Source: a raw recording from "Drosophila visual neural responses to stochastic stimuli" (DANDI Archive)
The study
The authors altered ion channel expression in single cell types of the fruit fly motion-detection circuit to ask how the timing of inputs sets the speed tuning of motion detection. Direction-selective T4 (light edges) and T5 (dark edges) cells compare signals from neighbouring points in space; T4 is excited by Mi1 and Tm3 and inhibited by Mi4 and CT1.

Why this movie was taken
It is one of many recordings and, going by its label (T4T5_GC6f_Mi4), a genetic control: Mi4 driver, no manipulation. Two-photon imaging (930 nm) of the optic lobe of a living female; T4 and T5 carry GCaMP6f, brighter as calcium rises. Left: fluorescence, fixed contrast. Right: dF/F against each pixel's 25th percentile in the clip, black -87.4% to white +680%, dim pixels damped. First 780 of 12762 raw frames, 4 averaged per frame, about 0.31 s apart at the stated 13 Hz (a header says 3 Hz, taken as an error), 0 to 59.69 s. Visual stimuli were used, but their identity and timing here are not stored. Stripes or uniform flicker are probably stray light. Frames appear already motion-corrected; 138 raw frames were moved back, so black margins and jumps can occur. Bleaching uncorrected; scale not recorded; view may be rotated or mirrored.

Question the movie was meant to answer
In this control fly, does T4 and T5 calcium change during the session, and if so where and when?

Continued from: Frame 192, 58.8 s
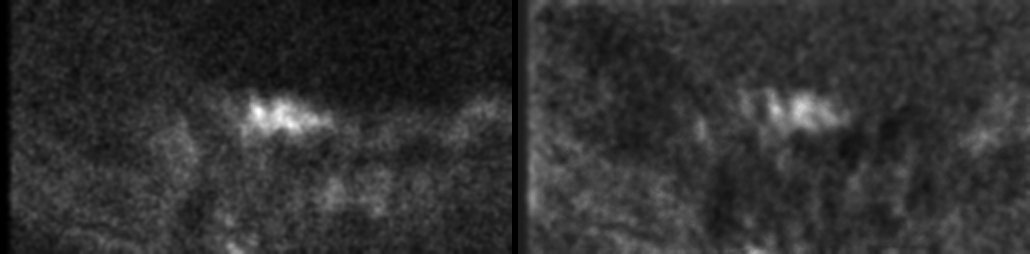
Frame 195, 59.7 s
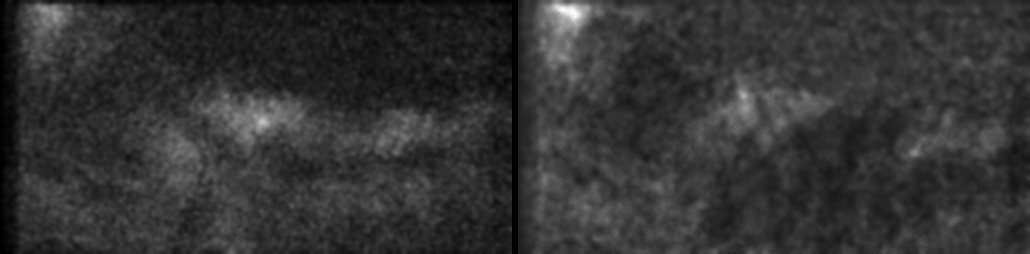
T4/T5 processes at the inner end of the upper band peak and then begin to clear their calcium, while the outer end of the oblique arm lights up. The clumps are brightest at 59.1 s; by 59.4 s the strongest dF/F has moved to finger-like strands nearer the junction, and by 59.7 s about four tenths of the peak rise remains as pumps and buffers restore the columns. The arm's outer corner, dark at 59.1 s, rises at 59.4 s and is intense by 59.7 s.

The same strands-then-corner order opened the first sequence at 9.8-11.4 s, again while stray light was climbing and with the middle of the upper band silent. This is therefore probably T4 beginning to answer the same light edge again, about 49 s later, rather than the end of another inward wave. The image shifts at both of the last steps, so displacement may hasten the fading and create the faint outer-band rise, but two matching orders make it a poor explanation for the corner. The lower band stays weak, and the clip ends before showing whether an outward wave follows.

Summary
T4 and T5 cells compare light from neighbouring points in space. When excitation outweighs inhibition they depolarize, calcium enters, and GCaMP6f brightens; pumps and buffers then restore rest. In this fly, long stretches near baseline were broken by local responses and travelling waves.

A patch of the oblique arm responded by 1.2 s. Upper-band strands peaked at 10.2-10.5 s. A wave then began at the arm's outer corner at 11.4 s, passed inward to the junction by 12.6 s and outward along the lower band, clearing from 14.5 s. A similar outward sequence ran from 23.7 to 27.1 s. Later sequences ran inward instead, along the upper band and into the arm, at 32.6-35.4 s and 44.9-47.4 s; the arm brightened again at 48.6-49.8 s. From 38.5 to 43.7 s small clumps flared in alternation without a wave. From 58.5 s the strands and then the outer corner repeated the opening of the first sequence as the clip ended.

Moving edges driving retinotopic neighbours in turn are the likeliest cause. Stray light climbed during the first, third and last sequences and fell during the second and fourth, suggesting light edges (T4) and dark edges (T5) in turn. Image shifts accompanied most waves and altered amplitudes and apparent decay.

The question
Yes, calcium changes, and the movie shows where and when: quiet at 0.0 s, lower band at 13.2-14.2 s and 25.8 s, inner upper band at 34.2-34.8 s, upper band more weakly at 45.5-46.5 s, and outer arm at 59.7 s. The changes are probably visually driven: stray light follows nearly the same course in this fly and three other controls, and all four respond most strongly in the same windows (about 11-14, 25-26, 34-35 and 46-47 s). In one of those flies, whose image barely shifts, activity travels in the same way.

Exact amplitudes and decay times remain unreliable because the image shifts. Without stimulus records, edge direction, speed and speed tuning remain unknown. T4 and T5 can be told apart only by inference from the stray light, and this clip cannot show what Mi4 contributes.

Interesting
1. Sequences come roughly every 12 s with stray light alternately climbing and falling, and the first starts again after about 49 s. This suggests a cycle of light and dark edges in one direction, then the other. I am fairly confident. Align the full recording to any recovered stimulus log, and record in darkness.

2. The lower band dominates both outward sequences and the upper band both inward ones, whether light is rising or falling. In other work T4 and T5 sharing a preferred direction end in the same lobula plate layer (PMC5582866), so the bands are probably two such layers with opposite preferences; one medulla (T4) and one lobula (T5) layer would each follow one polarity. The pattern is convincing, the anatomy an inference. Present edges in opposite directions with subtype-specific drivers and an anatomical stack.

3. Large image shifts often run opposite to where the tissue is active. The recording's motion correction may have followed the bright response, or the stimulus may trigger brain movement; shifts also occur without strong responses. Register the raw frames on a calcium-insensitive second reporter.

4. During steady bright light, an inner and an outer lower-band clump flare alternately every second or two. Local activity or movement in depth could cause this; imaging volumes would decide.

